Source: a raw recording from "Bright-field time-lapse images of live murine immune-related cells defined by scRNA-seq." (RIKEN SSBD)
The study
The depositors filmed single live mouse cells in bright field, then isolated each with an automated cell picker and profiled it by single-cell RNA sequencing, which gave its type. One set covers three cell lines (T cell, leukemia, hematopoietic progenitor), the other primary blood CD4+ T, CD8+ T and B cells.

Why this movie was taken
It is one of many recordings pairing a cell's appearance over time with a sequencing-defined type; it was not chosen for any event. This cell was typed as leukemia line; the three lines were imaged as a mixture (inferred from the file name). No treatment, stimulus or control is recorded; medium, temperature and substrate are unknown. Greyscale transmitted light, one focal plane, Nikon Ti2-E, 20x objective; brightness is optical contrast and depends on focus, not a reporter. 30 frames, 1 min apart, 0 to 29 min. Field 32 x 32 µm, enlarged 4x (0.08 µm per pixel as shown), fixed contrast. The crop appears re-centred on the cell (inferred), so travel cannot be measured and neighbours or debris may shift. Any other cell in view is of unknown type.

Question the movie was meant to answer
What do the shape, outline and internal texture of this cell look like over 29 min, and do they change?

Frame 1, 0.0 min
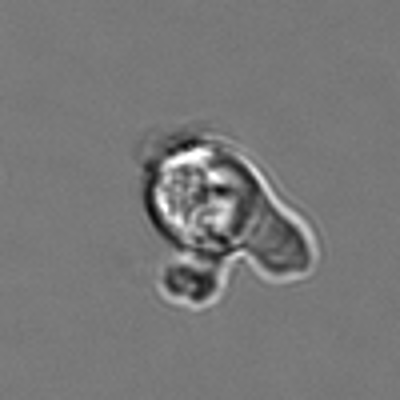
The system is a single mouse leukemia-line cell, typed afterwards by its RNA. Leukocytes of this kind carry a large nucleus in a thin layer of cytoplasm, bounded by a membrane over a contractile actin-myosin cortex. An even cortex keeps such cells round. Local actin assembly can push out a pseudopod, while pressure against a weakened cortex can inflate a bleb. Nothing was added as a recorded stimulus, so the movie probes how the cell's shape and interior behave spontaneously over 29 min, with contrast coming from refraction and focus.

At the start the cell is strongly asymmetric. Its body, roughly 9 µm across, holds refractile, granular contents, probably nucleus, vesicles and other organelles, though these cannot be told apart without labels. From one side it extends a broad, blunt lobe about 5 µm long, whose smooth, low-contrast interior suggests organelle-poor cytoplasm, as expected of a pseudopod or a large bleb. A smaller knobbly body, 4 µm or so, abuts the cell beside that lobe; it could be a uropod-like tail, a second protrusion, or an attached fragment. The cell may therefore be polarised and motile, or blebbing under stress; one frame cannot separate these, but whether the lobe persists, retracts or is rebuilt will help.

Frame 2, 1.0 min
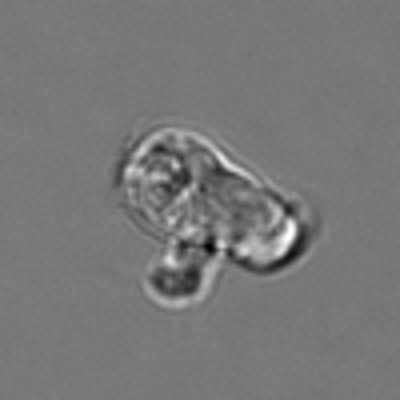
Within a minute the cell has probably pushed part of its contents out of the rounded body and into the lobe. The lobe has widened from roughly 5 to 7 µm and its once smooth interior is now textured, with a strongly refractile, rounded end. The body has lost its bright rim and looks flatter, while overall length stays near 16 µm, so this is redistribution more than extension. Cortical contraction around the body could drive such flow, with the lobe's cortex yielding or being rebuilt by actin; a tilt or focus shift could account for some of the contrast swap, but not easily for the new outline.

The lobe is therefore no longer an organelle-poor extension, though whether the nucleus is moving cannot be told. The small knob now appears joined to the body by a short neck, which favours a protrusion or tail over a loose fragment, without proving continuity. Such fast remodelling suggests an active cortex, but does not yet separate migration from stress blebbing.

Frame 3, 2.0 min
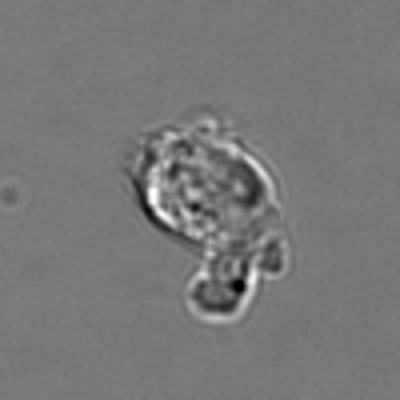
The cell has taken its broad lobe back into the body within a minute, so that extension was short-lived rather than a stable leading edge. Body and lobe now form one oval about 12 µm long, with granules spread through much of it. Retraction probably reflects actomyosin contraction, as in bleb recovery or pseudopod withdrawal, though rolling of the cell could foreshorten the lobe.

The knob persists on a thick neck and holds a dense granule near its outer edge. If this is the dark spot seen at the neck a minute ago, it has moved about 2 µm outward, which would support continuous cytoplasm and makes a loose fragment less likely. A second protrusion, 2–3 µm long, now sits beside the knob, either newly extended or a remnant of the lobe. The opposite end of the body has become uneven, with a small bump, which suggests new membrane activity there. Whether that side now becomes a front is still open.

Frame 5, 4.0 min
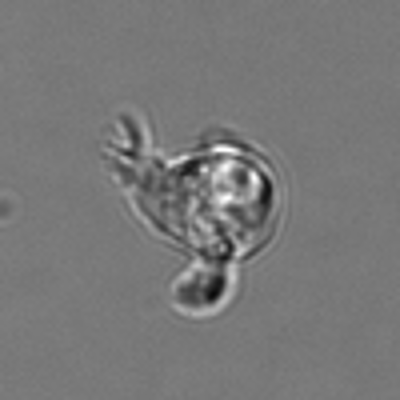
The cell first rounds up, then rebuilds its outline on the side away from the knob. By 3 min the body is nearly circular, about 10 µm across, the small protrusion beside the knob is no longer visible, and the bump on the far side has become a granular, rounded bulge about 4 µm wide. A minute later that region is a tapered arm about 6 µm long with a forked tip, and the body is teardrop-shaped. Uniform cortical tension probably rounded the body, before local actin assembly, perhaps within a bleb, drew out the arm. The fork resembles folded or ruffled membrane more than a simple pressure-inflated bleb, but a collapsing bulge is possible.

The knob keeps its size on a narrower neck, so it outlasts the neighbouring protrusions, as a uropod-like tail might. Its dark spot has blurred into a band, which weakens the earlier granule-tracking argument. Refractile contents now gather at the rounded side; whether they include the nucleus is unclear. Polarised migration remains unproven.

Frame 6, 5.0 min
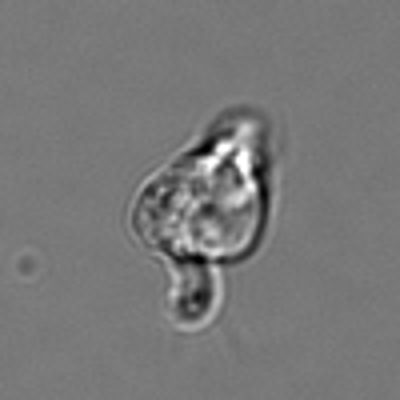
The cell has dropped its forked arm and raised a new protrusion from a different part of its surface, so it has not settled on that arm as a front. Where the arm stood, the margin is now smooth and rounded, while a blunt, strongly refractile peak rises from a margin that carried only a faint, low cap a minute ago. Cortical contraction probably reabsorbed the arm while pressure or new actin assembly pushed out the peak. The arm swinging round or the cell rolling could look similar, but the granular cytoplasm stays on the former arm side and the smoother contents opposite it, which makes a large turn less likely. The peak's brightness may partly reflect tilt out of focus.

The knob has become a finger about 5 µm long, its swollen head now nearly as narrow as its neck. This suggests a deformable process, but the dark line across its base leaves continuity with the body unproven. The finger and peak lie roughly opposite, as in a polarised cell, though one frame cannot show that the axis will last.

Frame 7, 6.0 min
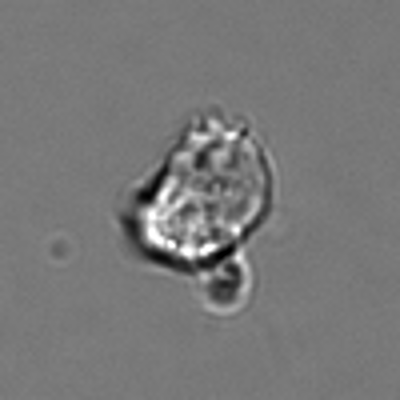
The cell has given up its single peak within about a minute of raising it, and the cortex is now active at two places. The peak's tip is replaced by a broader margin with several short, uneven projections, more like small ruffles or a collapsing, folded membrane than a pressure-inflated bleb. The smooth margin where the forked arm once stood is now angular and strongly refractile, with a small pointed corner, so membrane is probably being pushed out or lifted from the focal plane there; tilt could contribute to its brightness.

Granular texture now reaches across much of the body, so the granular and smooth halves are less distinct, through cytoplasmic mixing or rolling. The finger has shortened from about 5 to 4 µm and rounded up again, and its base lies nearer the formerly smooth side. This fits a flexible tail, but an adhering fragment could also shift. The peak itself did not last, yet the rough margin stands within about 15° of where it was and still about 155° around the body from the finger. The finger–front axis has therefore survived a second minute, although the second active corner shows that the front is not exclusive.

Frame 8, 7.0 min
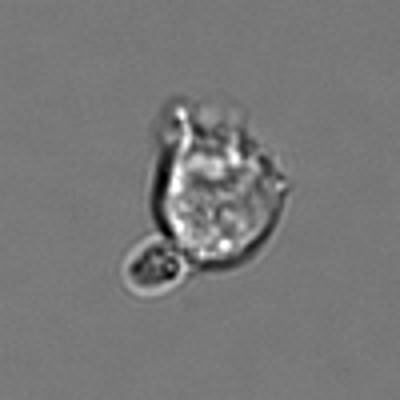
The cell has probably turned as a unit by roughly 50–60°, while its ruffled side has become more active. The knob has moved about 5 µm around the body. A similar turn would carry the earlier rough margin to the uneven flank now ending in a small point, and the angular corner toward the new spike about 3 µm long, so the parts seem to have kept much of their order. Independent sliding of the knob remains possible. This weakens my 5-minute argument against a large turn: some apparent switching of protrusion sites may be rotation.

Between spike and point, faint, out-of-focus folds now cover a broad margin, probably actin-driven ruffles or collapsing bleb membrane, while the opposite margin stays smooth. That again places an active side roughly opposite the knob. The knob, about 5 by 4 µm, contains dark granules, but a nearly complete rim surrounds it, so an attached fragment or bleb-like body is as plausible as a tail.

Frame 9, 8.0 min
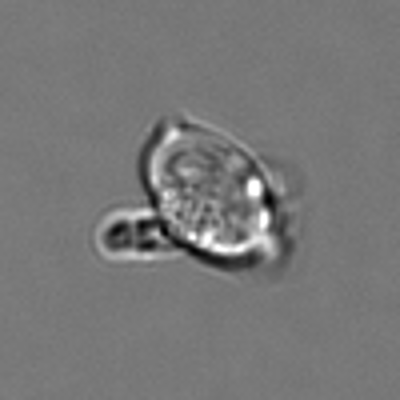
The cell has smoothed its ruffled side within a minute: the folds and the 3 µm spike have given way to a thin, gently curved margin between two corners, and the body is now an oval roughly 14 by 9 µm. The folded membrane was probably pulled taut by cortical tension or filled by cytoplasm moving in behind it; tilting of the folds out of focus could contribute. Hazy material beside the far end suggests that some membrane activity continues there, above or below the focal plane.

The knob has stretched from about 5 to 6 µm and narrowed, and its pale rim now opens toward the body. This weakens last minute's case for a separate fragment and favours a deformable process, although the body overlapping its base could hide a boundary. Fine granules fill the knob side of the body, while a smoother, banded oval lies near one corner, possibly nucleus or a large vacuole.

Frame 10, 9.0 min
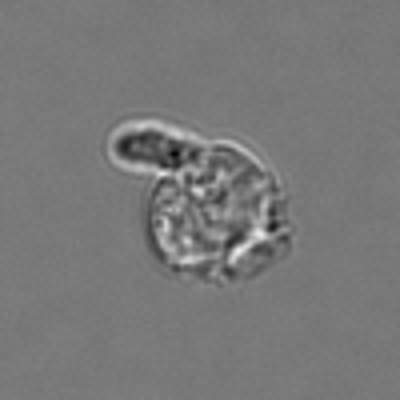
The cell has rounded up and changed how its body sits on the knob. The two-cornered oval is now a nearly circular body about 11 µm across, probably because cortical tension pulled in the corners. The knob has lengthened to about 7 µm, and its base has moved some 70° around the body while its own axis tilted only about 15–20°. That fits the body swinging or reshaping around a flexible base better than a rigid turn.

One edge of the knob now runs smoothly into the body outline, and no dark line crosses its base. This is the best evidence so far for a continuous, tail-like process, though overlap could still hide a boundary. Where hazy material lay at the far end, a smooth flap about 5 µm wide now stands beyond a bright fold, either a bleb or a thin actin-rich sheet, possibly just brought into focus. Granular contents now fill much of the body, and the banded oval is no longer distinguishable, so its identity stays open.

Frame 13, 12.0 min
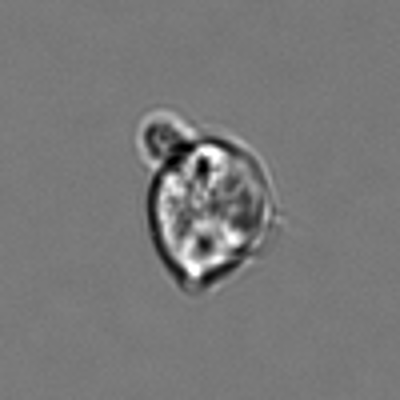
The cell pushes the flap out into a real protrusion and then withdraws it, all on the side away from the knob. By 10 min the flap site is a broad arm about 6 µm long with an uneven, folded end. A minute later the arm is a narrower stalk, roughly 4 by 3.5 µm, and by 12 min only a short point remains. Actin assembly probably drew the arm out, and cortical contraction then emptied and reabsorbed it. Tilting out of focus could hide part of the stalk. An active side has formed opposite the knob before, so these repeats favour a loose, recurrent polarity over randomly placed blebbing.

The knob shortens from about 7 to 4 µm, partly by withdrawal or overlap. Dark bands now lie at its base, weakening the 9-minute evidence for continuity. The body gains a thick dark rim and bright interior while the knob keeps its pale rim, so the body has probably thickened or lifted relative to it; a focus shift may contribute. The two new dark spots inside are therefore not necessarily new structures.

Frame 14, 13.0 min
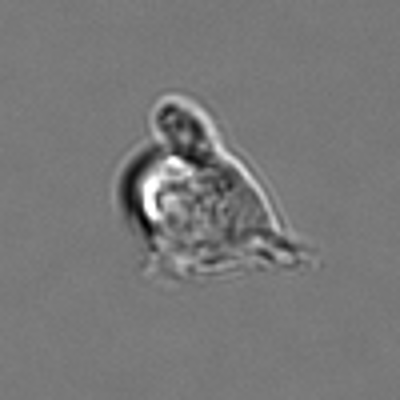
The cell has spread a broad, folded front on the side away from the knob, within a minute of drawing its arm back to a point. The nearly round body is now fan-shaped, and a margin roughly 13 µm wide carries stacked ridges and ends in a thin, trailing tip at one corner. Actin assembly along this edge probably drives ruffling of a sheet, since a pressure-inflated bleb would look smoother and rounder. Collapsing membrane remains possible. Protrusions have faced away from the knob through most of the preceding minutes, and this one, centred about 165° from it, strengthens the case for recurrent front–rear polarity, though directed travel cannot be measured.

The body has probably flattened unevenly: its former thick dark rim survives only on one flank, beside a bright crescent, while the other flank is thin and finely granular. The two dark spots are gone, which supports reading them as optical. The knob has stretched to about 5.5 µm, and its pale rim runs unbroken into the thin flank. This again favours a uropod-like tail, although a dark band still crosses much of its base.

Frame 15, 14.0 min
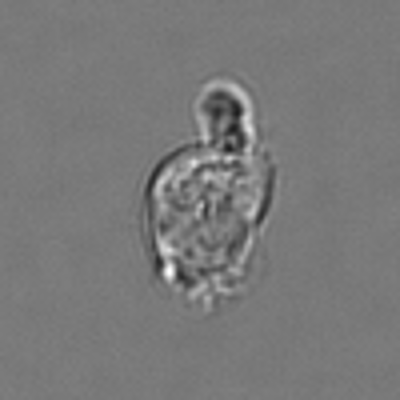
The cell has pulled in its broad front without losing the axis: the ruffled margin has narrowed from about 13 to 7 µm and its trailing tip is gone, but short, uneven projections remain opposite the knob. Cortical contraction probably gathered the sheet while actin kept the edge folded; a collapsing sheet left as crumpled membrane, or rolling, could look similar.

The body has changed from a fan to an oval about 10 µm wide. Its bright crescent is gone and granules now spread across most of it, so the body has probably evened out in thickness, with focus contributing. On the formerly thin flank, a smooth, dark-edged shoulder about 5 µm long ends in a notch, perhaps a broad bleb or an overlapping fold.

The knob keeps its length of roughly 5 µm and contains dark material down to its base. However, its pale rim no longer runs smoothly into the flank, which weakens last minute's evidence for continuity.

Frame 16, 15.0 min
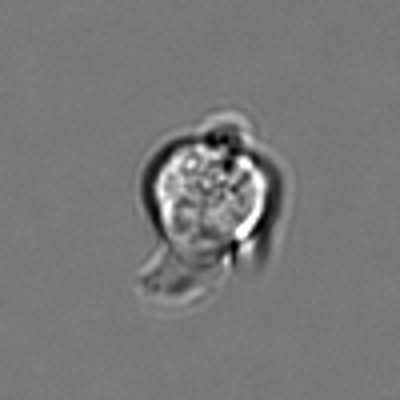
The cell has contracted its body into a compact, nearly round form while redeploying membrane at both ends of its axis. The thick dark rim and bright interior have returned, as at 12 min, so the body has probably thickened under cortical tension, though focus contributes.

The crumpled front has given way to a smoother, pale-rimmed lobe about 4–5 µm long, offset to one side and holding some dark contents. Pressure from the contracting body may have inflated it as a bleb, or actin may have rebuilt the front. The shoulder on the opposite flank now extends past the body as a streaked, fading fold, probably a sheet leaving the focal plane.

The knob has shrunk from about 5 µm to a 2–3 µm cap, with dark spots at its base and just inside the body. Withdrawal of its contents would support continuity, but tilting or sliding over the body could look similar. A half-turn exchanging knob and lobe cannot be excluded, but shortening in place is simpler.

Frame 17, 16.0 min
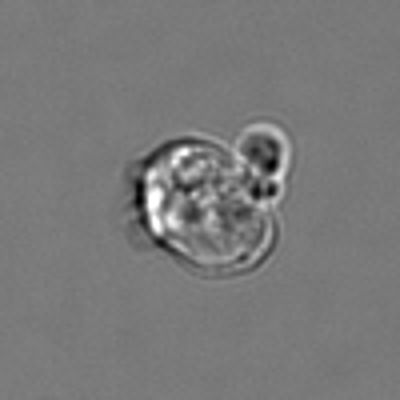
The cell has withdrawn or tilted its lobe out of view and gathered into a nearly round body about 11 µm across, while the knob has re-emerged from a 2–3 µm cap. The knob now has a rounded head about 4 µm wide and a smaller bulge at its base holding two dark granules. Refilling with cytoplasm could explain this. A shallow roll uncovering hidden material is at least as likely: the knob has also shifted about 35° around the body, and faint haze lies near where a similar turn would carry the lobe. This weakens last minute's reading of simple withdrawal in place.

The streaked fold has gone, and a smooth, thin crescent borders the flank beside the knob, perhaps a shallow bleb or sheet settling against the body. The thick dark rim and bright inner band survive mainly opposite the knob, so the body is probably uneven in height or tilted. The knob's pale rim meets the body across dark spots and bright patches, leaving continuity unresolved.

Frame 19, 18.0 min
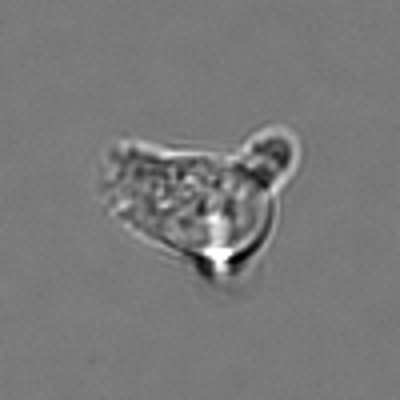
The cell rounds up almost completely, then lengthens into a new, broad front away from the knob. At 17 min the body is about 11 µm across, with only a faint, smooth bleb-like bump, about 2 µm wide, nearly opposite the knob. A minute later the cell body spans some 14 µm, with straight flanks and a ragged end about 6 µm wide. Granules fill much of this extension, so cytoplasm probably flowed in as actin drove the folded edge outward; the bump may have been an early stage, but the front does not sit exactly on it. Yet another active side facing roughly away from the knob, about 130° around the body, again favours recurrent polarity.

Beside the flank that held the thin crescent, the surface now forms a strongly refractile peak with a bright streak running inward, like the 5-minute peak. It is probably a steep fold or raised protrusion, its brightness partly lensing.

The knob has stretched to about 5 µm, keeping roughly its position, and its rim joins the body outline on one side. This favours a flexible tail, but the dark band at its base leaves continuity unproven.

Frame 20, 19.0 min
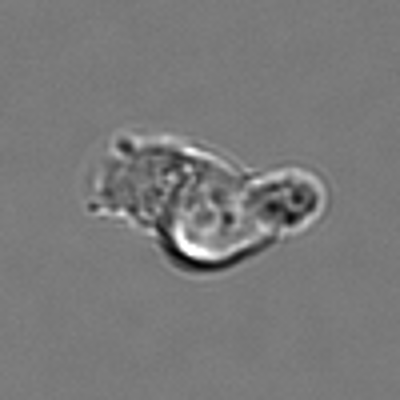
The cell keeps its front for a second minute and lines up its parts along one axis, becoming more clearly polarised. The thin, finely granular front remains about 6 µm wide opposite the knob, with a small dark projection at each corner, probably actin-supported folds or short retraction remnants. With the knob extended, the whole complex now spans about 19 µm, up from roughly 16–17 µm.

The refractile peak has relaxed into a smooth, thick-rimmed bulge, so the peak was probably a steep, transient fold. A step in the flank separates this bulge from the flatter front, suggesting that a thicker central body, perhaps including the nucleus, sits behind spread cytoplasm. The ring about 2 µm across inside it could be a vacuole or simply a focus effect.

The knob has lengthened to about 6 µm and swung into line with the body. The dark band across its base has opened, leaving grey, granular material reaching the body. This strengthens the case for a uropod-like tail, although overlap could still hide a boundary.

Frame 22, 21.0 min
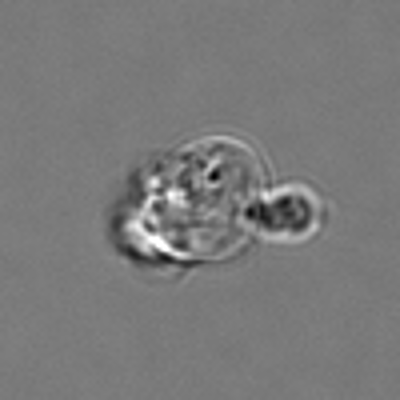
The cell gives up its extended front, apparently in two steps, but keeps membrane activity opposite the knob. By 20 min the broad edge has narrowed to a ragged tip with a folded spike 3–4 µm long at one corner, and the flanks are drawn in. A minute later the body is nearly round, about 10 µm across, and the front is a crumpled, refractile mass, partly out of focus. Actomyosin contraction probably gathered the sheet faster than its membrane could be absorbed; fresh ruffles are an alternative.

At 20 min the body's margin runs unbroken across the knob, leaving only about 3 µm outside, so body and knob overlap at different heights. The knob then re-emerges about 6 µm long, its dark, pointed base reaching inside the body outline. Its changing length is therefore partly overlap, and the 19-minute case for continuity is weaker.

The 2 µm ring survived to 20 min, favouring a real vacuole or organelle over a focus effect, but is no longer distinguishable now.

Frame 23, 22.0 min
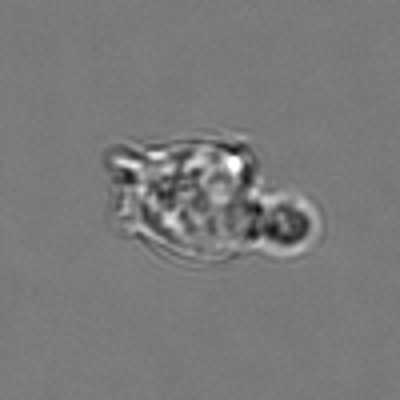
The cell has reopened its crumpled front into a ragged edge, keeping activity opposite the knob for another minute. The near-round body is now an angular oval about 12 by 9 µm. The refractile mass has gone from one corner of the front, while a folded spike about 3 µm long stands at the other, with a thin, uneven margin between them. The cell probably absorbed or unfolded the old membrane as actin raised a new fold. A roll about the cell–knob axis could also swap the corners while leaving the knob in place.

The formerly smooth shoulder beside the knob has become a dark-rimmed corner around an intense bright spot, probably a steep, locally thickened bulge whose curvature focuses light, rather than a new organelle.

The knob has shortened from about 6 to 5 µm. Its pointed base has given way to two dark spots at the junction, with grey material between, and one side of its rim runs into the body outline. This modestly favours a neck again, though overlap remains possible.

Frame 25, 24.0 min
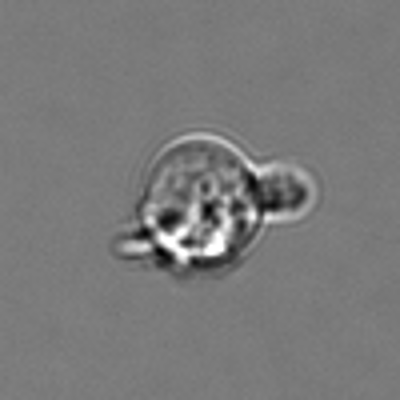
The cell gathers its front into a single fold while its body rounds up, then appears to turn slightly as a whole. By 23 min the ragged edge has gone, leaving a tapered, refractile spike 4–5 µm long. By 24 min the spike is a slimmer finger about 3 µm long, with crumpled membrane at its base. Actomyosin contraction probably emptied the sheet and left a stiffer fold, perhaps supported by actin. Between 23 and 24 min, knob and spike both shift around the body in the same sense, by roughly 30–35°, while staying approximately opposite, which suggests a shared turn more than new protrusion sites.

At 23 min a smooth, rounded domain about 5–6 µm wide is clear of the granules. It is a good nuclear candidate, though a focus effect is possible, and its border blurs a minute later. The dark rim beside it turns bright as refraction intensifies near the spike, so the body has probably tilted too. The knob remains 4–5 µm long; a dark band across its base leaves continuity unresolved. At 23 min a faint, straight strand also reaches several micrometres outward from the knob's tip, though it is not clear a minute later. It may be a retraction fibre drawn out behind a tail, which would favour a uropod over a loose fragment.

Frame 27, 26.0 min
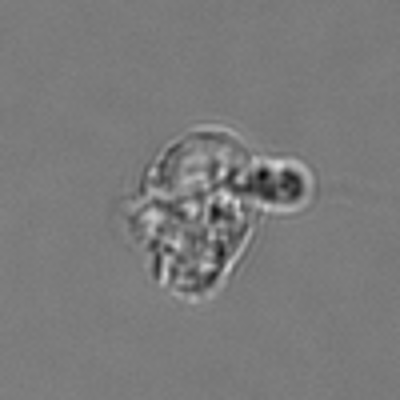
The cell reopens its gathered fold into a broad front, then pours granular cytoplasm into a new lobe to one side. By 25 min the slim finger has given way to crumpled membrane opposite the knob, bordered by a faint, smooth veil about 3 µm deep, perhaps a thin actin-rich sheet or shallow bleb. By 26 min the veil is gone and the body is about 14 µm long, tapering to a blunt end roughly at right angles to the knob. Cortical contraction behind a newly yielding or actin-driven margin could drive this. Ragged membrane still reaches the former front, so the active edge probably spread sideways, though rolling could contribute. The front–rear axis is looser than mere opposition to the knob.

The intense refraction has faded, consistent with flattening. A smoother dome beside the knob still has few granules, modestly supporting the nuclear candidate. Dark material now runs from the knob about 2 µm into the body, again favouring a tail without excluding overlap. The faint strand beyond the knob's tip is visible in both minutes, nearly in line with the knob and at least 5 µm long. Its return makes a chance fringe less likely and suggests a retraction fibre trailing from a tail.

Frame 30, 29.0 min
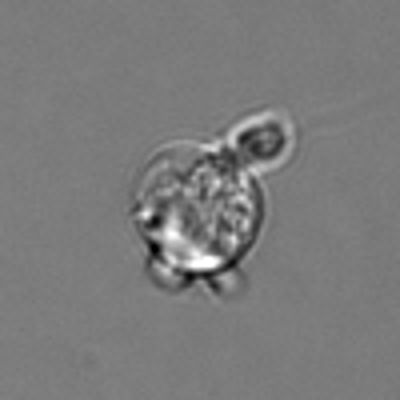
The cell extends its lobe once more, then contracts into a sphere and ends the movie with small blebs. At 27 min the body is about 15 µm long and ragged at the end; a minute later it is nearly round, with only a thin crumpled fringe. By 29 min it is about 10 µm across, thick-rimmed and strongly refractile, and two smooth, rounded bulges about 3 µm wide replace the fringe. Cortical contraction probably raised the pressure that inflated them, though out-of-focus membrane remnants are possible.

The knob swings by roughly 30° while the front stays put, widening their separation from about 105° to 140°. Grey material bridges its narrow base. The strand beyond its tip, seen since 23 min, is now at its clearest, runs at least 5 µm from the cell and turns in the same sense by about 20°. This makes a retraction fibre more likely than an optical fringe, and favours a flexible, uropod-like tail, although overlap at the base remains possible.

Over 29 min the cell repeatedly spreads and rounds while the knob persists, suggesting loose polarity with both ruffling and blebbing. Migration and stress remain unresolved without travel data or labels.

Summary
This leukemia-line cell behaves as a soft, contractile body that repeatedly spreads and rounds up, with no recorded stimulus. Cortical actomyosin probably pulls it round, while local actin assembly or pressure pushes membrane out.

At 0 min it carries a blunt lobe and a small knob. The lobe fills with granular contents at 1 min and is withdrawn by 2 min. Protrusions then come and go within one to three minutes: a forked arm (4), a refractile peak (5), ruffles (6–7) and an arm (10–11) that stretches the whole complex to about 20 µm, its longest. A broad folded front about 13 µm wide forms at 13 min, and a second elongated, polarised form, about 19 µm with the knob, at 19 min. Spreading at 26–27 min ends in rounding. By 29 min the body is about 10 µm across with two smooth, bleb-like bulges.

The knob persists throughout, changing length and position. From about 3 min the main active margin stays on the side away from it, mostly 130–170° around the body, loosening to about 105–115° at 4 and 26–27 min. This suggests loose polarity, although rotation accounts for some apparent relocation. From 23 min a faint strand trails from the knob's tip in most frames.

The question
Yes, shape, outline and texture all change, repeatedly and within a minute. The body alternates between near-round (3, 12, 17, 29 min) and oval, fan-shaped or elongated (8, 11, 13, 19, 27 min). The outline switches between smooth, ruffled and bulging, while the knob is the only outer feature that lasts from start to finish.

The movie answers clearly for shape and outline, with 0, 11, 13, 19 and 29 min showing the range. It answers only partly for texture: granules do spread and gather, but thickness, tilt and focus also alter contrast, and the nucleus is never identified securely. It cannot show whether the cell migrates or is stressed. Nor can one cell show what is typical, but two other recordings of this line also show repeated spreading and contraction with a blunt, strand-trailing end opposite the active one, while one T-line and one progenitor cell stayed nearly round.

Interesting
1. The knob outlasts every other protrusion and usually lies opposite the active margin. It may be a uropod-like tail, or an attached fragment or apoptotic body. I lean towards a tail: grey material bridges its base at 19 and 29 min, a strand trails from it, and sister cells have a similar rear, but overlap at 20 min is a warning. Membrane and cytoplasmic dyes with photobleaching of the knob would test continuity; ezrin or CD44 staining would test uropod identity, since T-cell uropods are enriched in ezrin-family proteins (PMC3619129).

2. Folded fronts (13, 19 min) and smooth bulges (29 min) occur in one cell, perhaps because the balance between actin assembly and cortical tension shifts. In primary T cells, partial loss of Arp2/3 disrupts lamellipodia and favours blebs (PMC7028084). I am fairly confident of the two forms, much less of the cause. LifeAct and myosin reporters, with Arp2/3 or myosin inhibition and a viability dye, would separate ruffling, blebbing and stress.

3. The strand beyond the knob is visible at 23 min and from 25 to 29 min, runs at least 5 µm and turns with the knob, so it is probably a retraction fibre rather than a fringe. Confidence is moderate; whether it anchors the cell is unknown. Interference reflection microscopy and membrane labelling would reveal adhesion.

